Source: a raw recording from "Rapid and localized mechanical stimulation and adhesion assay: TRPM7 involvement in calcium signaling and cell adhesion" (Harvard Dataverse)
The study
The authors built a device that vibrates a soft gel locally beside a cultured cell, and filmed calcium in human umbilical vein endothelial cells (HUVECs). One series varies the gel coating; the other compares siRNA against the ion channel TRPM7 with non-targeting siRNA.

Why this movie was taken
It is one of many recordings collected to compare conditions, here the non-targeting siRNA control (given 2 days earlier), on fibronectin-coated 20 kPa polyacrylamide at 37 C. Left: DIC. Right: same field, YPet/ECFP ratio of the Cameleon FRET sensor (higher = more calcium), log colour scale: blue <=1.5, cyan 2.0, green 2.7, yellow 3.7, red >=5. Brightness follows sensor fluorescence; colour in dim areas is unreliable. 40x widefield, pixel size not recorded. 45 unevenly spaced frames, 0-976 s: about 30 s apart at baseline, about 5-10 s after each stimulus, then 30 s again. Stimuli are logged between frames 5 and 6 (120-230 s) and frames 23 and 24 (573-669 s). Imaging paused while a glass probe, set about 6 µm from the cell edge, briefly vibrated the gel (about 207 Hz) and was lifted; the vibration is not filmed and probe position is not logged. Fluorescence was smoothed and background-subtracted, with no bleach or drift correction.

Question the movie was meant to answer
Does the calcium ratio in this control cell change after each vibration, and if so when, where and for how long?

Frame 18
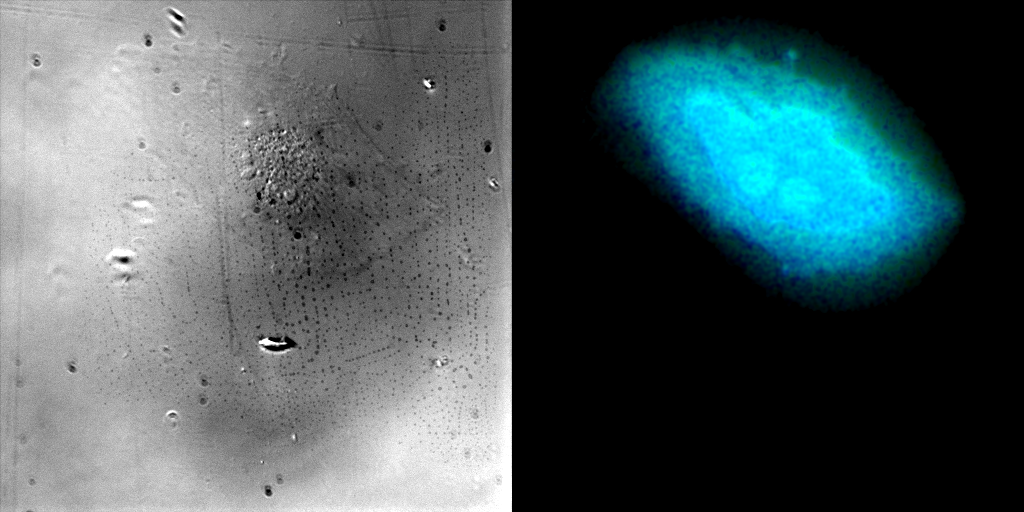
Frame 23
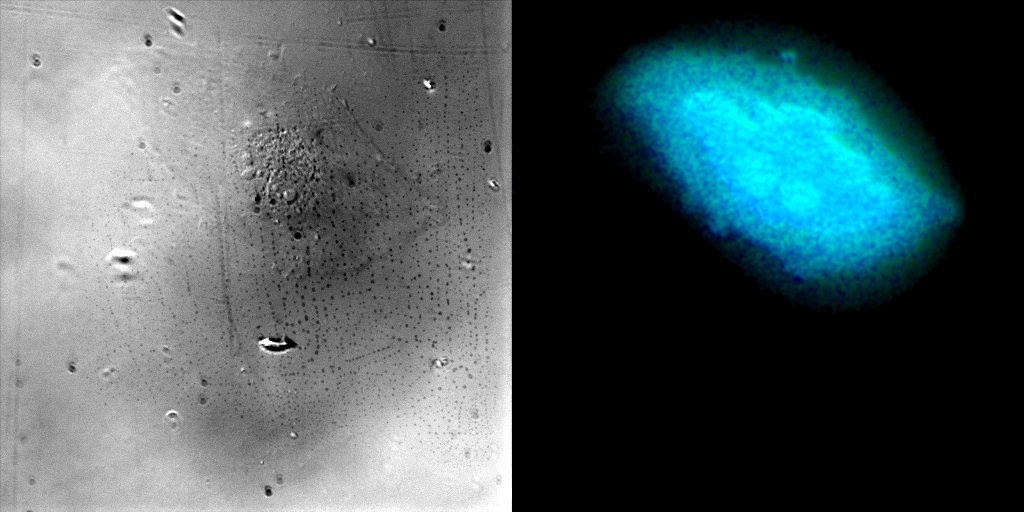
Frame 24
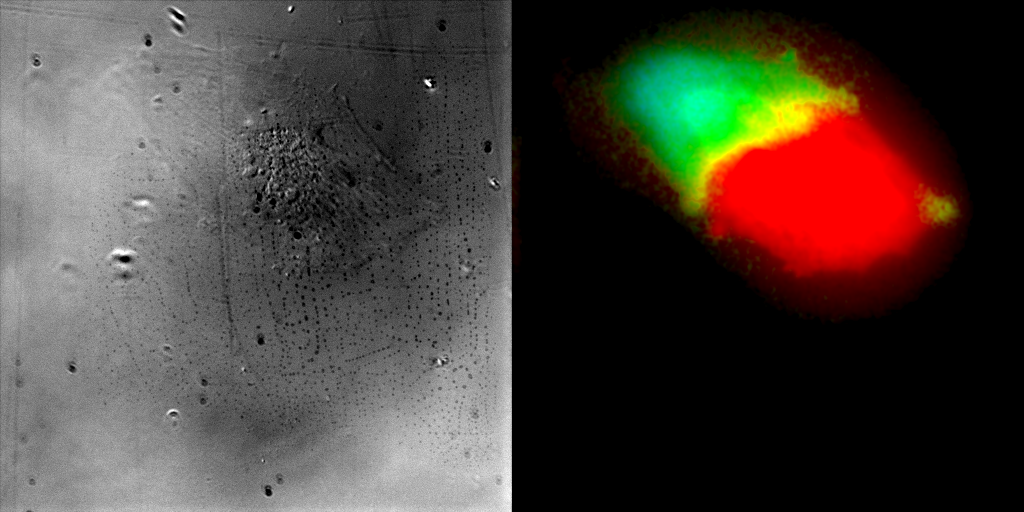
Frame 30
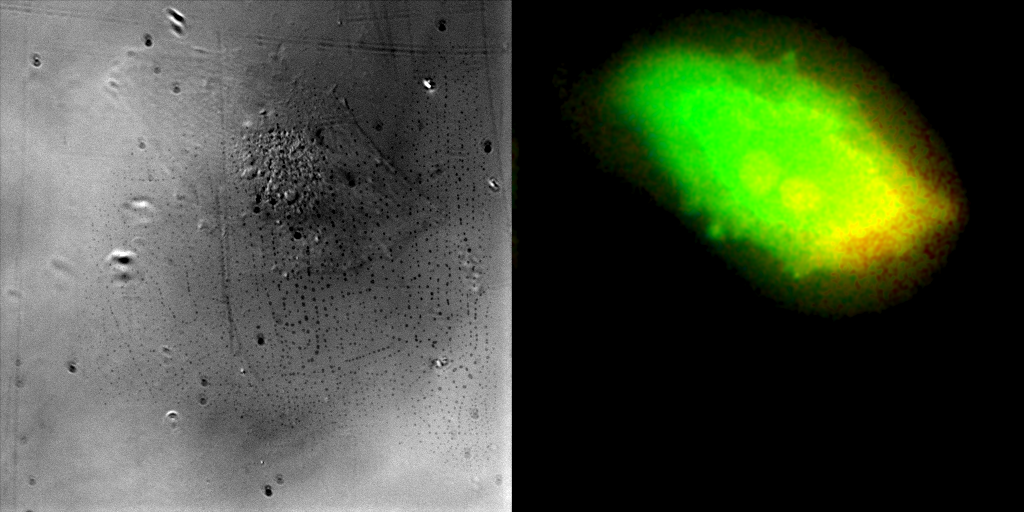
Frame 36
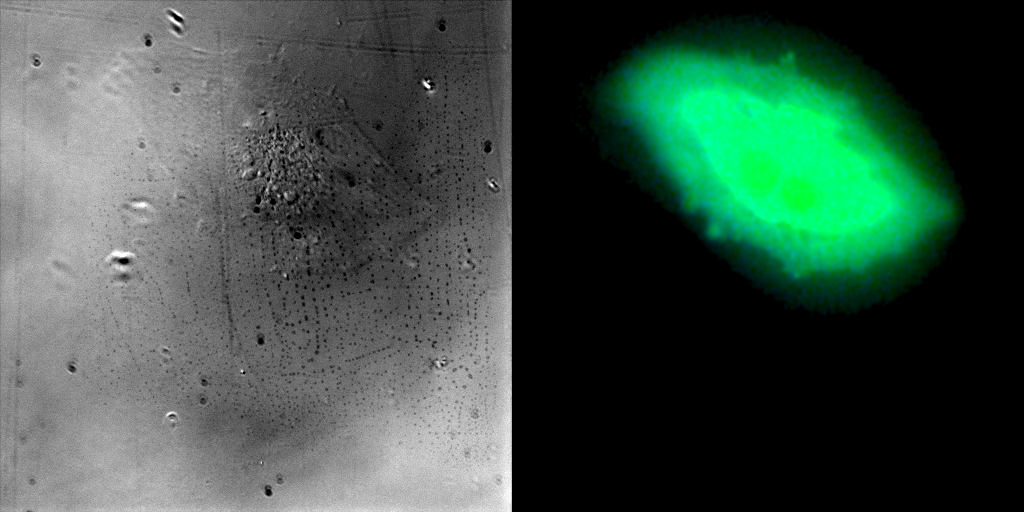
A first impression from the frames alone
A steep, nearly straight calcium front crosses the cell, then fades before fully raising the far end. Seen: at 669 s the Cameleon ratio falls from the scale limit (5) to about 2.3 across a narrow band spanning the cell's width. The band then moves far-endward within 5 s, but the far end peaks at only about 3.2. Established: simple diffusion from a local source broadens as it travels, whereas regenerative ER release can keep a front steep. Inference: release may have been regenerative in the hot half and organelle-rich centre and failed beyond it, where ER or IP3 could be sparser. Clipping at 5 and saturation of the sensor could also make a smooth gradient look like an edge, so this is open.

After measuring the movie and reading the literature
One calcium front fades before cell's far end
In one blood-vessel cell, after the second of two vibrations, a high-calcium zone advanced over roughly two thirds of the cell in seconds, then blurred and only partly raised the far end; whether calcium was released by a self-sustaining process, supplied by other means or simply spread was not tested.

The cause of this event was not tested: there are no unclipped channels, drug blocks, ER marker or probe position, and the one comparison I could make did not single out regenerative release. It is one event, in 1 of 6 cells examined and after 1 of this cell's 2 vibrations.

What is seen is real. At 669 s the near half is above the display limit and the far end is 2.28 against a baseline of 1.93. Five seconds later the ratio-4 level has moved 57-72 px, roughly 25 um at the inferred scale. By 680 s it has slipped back and the gradient has spread; the far end never exceeds 3.21. 'Steep, nearly straight' is too strong. Normal to the front, the fall from 4.5 to 2.7 takes 57 px (about 23 um), then 70 px, and at 669 s the front is tilted by about 60 px. Clipping covers more than half the cell's pixels in frames 24-26; it makes the red area look flat and hides the hot side. Smoothing and my averaging are too fine to create the gradient, and drift is negligible.

Steepness alone does not show regeneration, because saturable buffers can keep passive diffusion steep. One-dimensional fits give errors of 0.047-0.049 for redistribution only, 0.047-0.050 with influx in the hot half, 0.027 for supply over a bounded area without threshold, 0.029-0.032 for threshold release that stops, and 0.041-0.042 for release everywhere. This hints at calcium supplied ahead of the 669 s front over a limited area, but not at how. The fits had one or two starts, are not converged, and the favoured ones carry four more parameters; an earlier unconverged round ranked them the other way. Passive spread stays possible.

Two results count against the reader's account. The simpler supply fits at least as well as failing release. And the front had crossed the far border of the organelle patch seen in DIC (by eye) by 674 s, so it did not fail there.

None of five other movies shows a front fading part-way. One control shows a gradient that fills the cell, one was hot everywhere at once, one responded weakly, two not acutely.

The source paper says only that responses weaken with distance. The group's 2011 paper, the nearest I opened, sorts responses into global and local and finds that emptying the ER or blocking PLC makes most local. That makes ER release a candidate here by analogy only. Abortive calcium waves are already a known class. What is left as new is the timing and shape of one partly clipped front.

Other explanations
1. Bounded, non-regenerative supply (stretch-channel influx or simultaneous IP3-driven release, decaying). For: lowest error, 0.027 vs 0.029-0.032 for failing threshold release. Against: 2011 paper reports minimal stretch >50 um from the stimulation site, though probe position here is unlogged. 0.4.
2. Passive buffered diffusion from the hot half. For: near end always >= far end until flat; the 4.5-to-2.7 width grew from 57 to 70 px; buffer saturation can keep a front steep; clipping hides the driving amplitude; geometry ignored. Against: under-predicts the far side of the 674 s front (far-front error 0.11-0.13 vs 0.036-0.069), in unconverged fits. 0.3.
3. Regenerative ER release failing at a boundary (the reader's). For: fits nearly as well; unbounded release over-raises the far end. Against: no better than rival 1; front passed the organelle border seen in DIC; 0 of 5 other movies show it; no ER or drug test. 0.2.
4. Regenerative release throughout, with saturation or decay limiting the far end: 0.041-0.042, better than passive, worse than bounded. 0.05.
5. Clipping, sensor saturation, or channel-timing artefact as the whole effect: ratios 4.5 to 2.7 are unclipped and move. 0.05.
Separate question, the trigger: a transient membrane wound could start any of 1-4. DIC shows a debris-like object vanishing after the second stimulus, no evident damage; untested, 0.15.

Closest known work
Nearest, PMC3203865 (opened in passages; Nishitani 2011). Same: HUVEC, gel vibration, ECFP/YPet Cameleon, far versus near response; 80% global and 20% local in controls; thapsigargin or U73122 give mostly local; proposed stretch-channel influx, then PLC/IP3, then ER release. By its half-of-near criterion this cell is borderline global (0.54 at frame 27; peak clipped). Left as new: only the shape, speed and partial fading of one front, not found in the passages read.
PMC4300085 (opened in passages): model of abortive and propagating IP3-receptor waves, citing abortive waves in Xenopus oocytes. Same: waves that fade near their origin. Differs: theory, not endothelium or mechanical stimulus.
PMC7895973 (opened in passages): MCF7 laser wounds, influx plus diffusion at about 27 um2/s, closure 5-7 s. Same: limited spread then recovery, modelled with diffusion and pumping. Differs: cell, laser wound.
PMC3531288 (abstract only): mechanically started endothelial calcium waves, intercellular, with a calcium-induced release model.
PMC4168753 (abstract only): deformation versus micro-injury in osteoblasts.

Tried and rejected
- Constant-diffusivity model: best D 43-66 um2/s, rms 0.054-0.062, misses the 674 s front (3.70 vs 4.87 at +80 px). Constant D cannot describe buffer saturation, so this does not reject passive spread.
- First buffered fits: source 0.086-0.111 and release 0.156-0.307, worse than passive 0.052-0.060; stopped early and unconverged, redone on a coarser grid.
- Not rerun: passive model from the same starting values as the supply models, and a 2D version. The ranking is therefore provisional.
- Using brightness to find sensor leak or a wound: abandoned, brightness is saturated over most of the cell.
- ER boundary: no ER marker. The DIC organelle patch, judged by eye, ends before the front's 674 s position, which counts against failure at that border.
- Comparing front widths in other movies: D2-C7 was uniformly hot by its first frame and C9 is noisy.

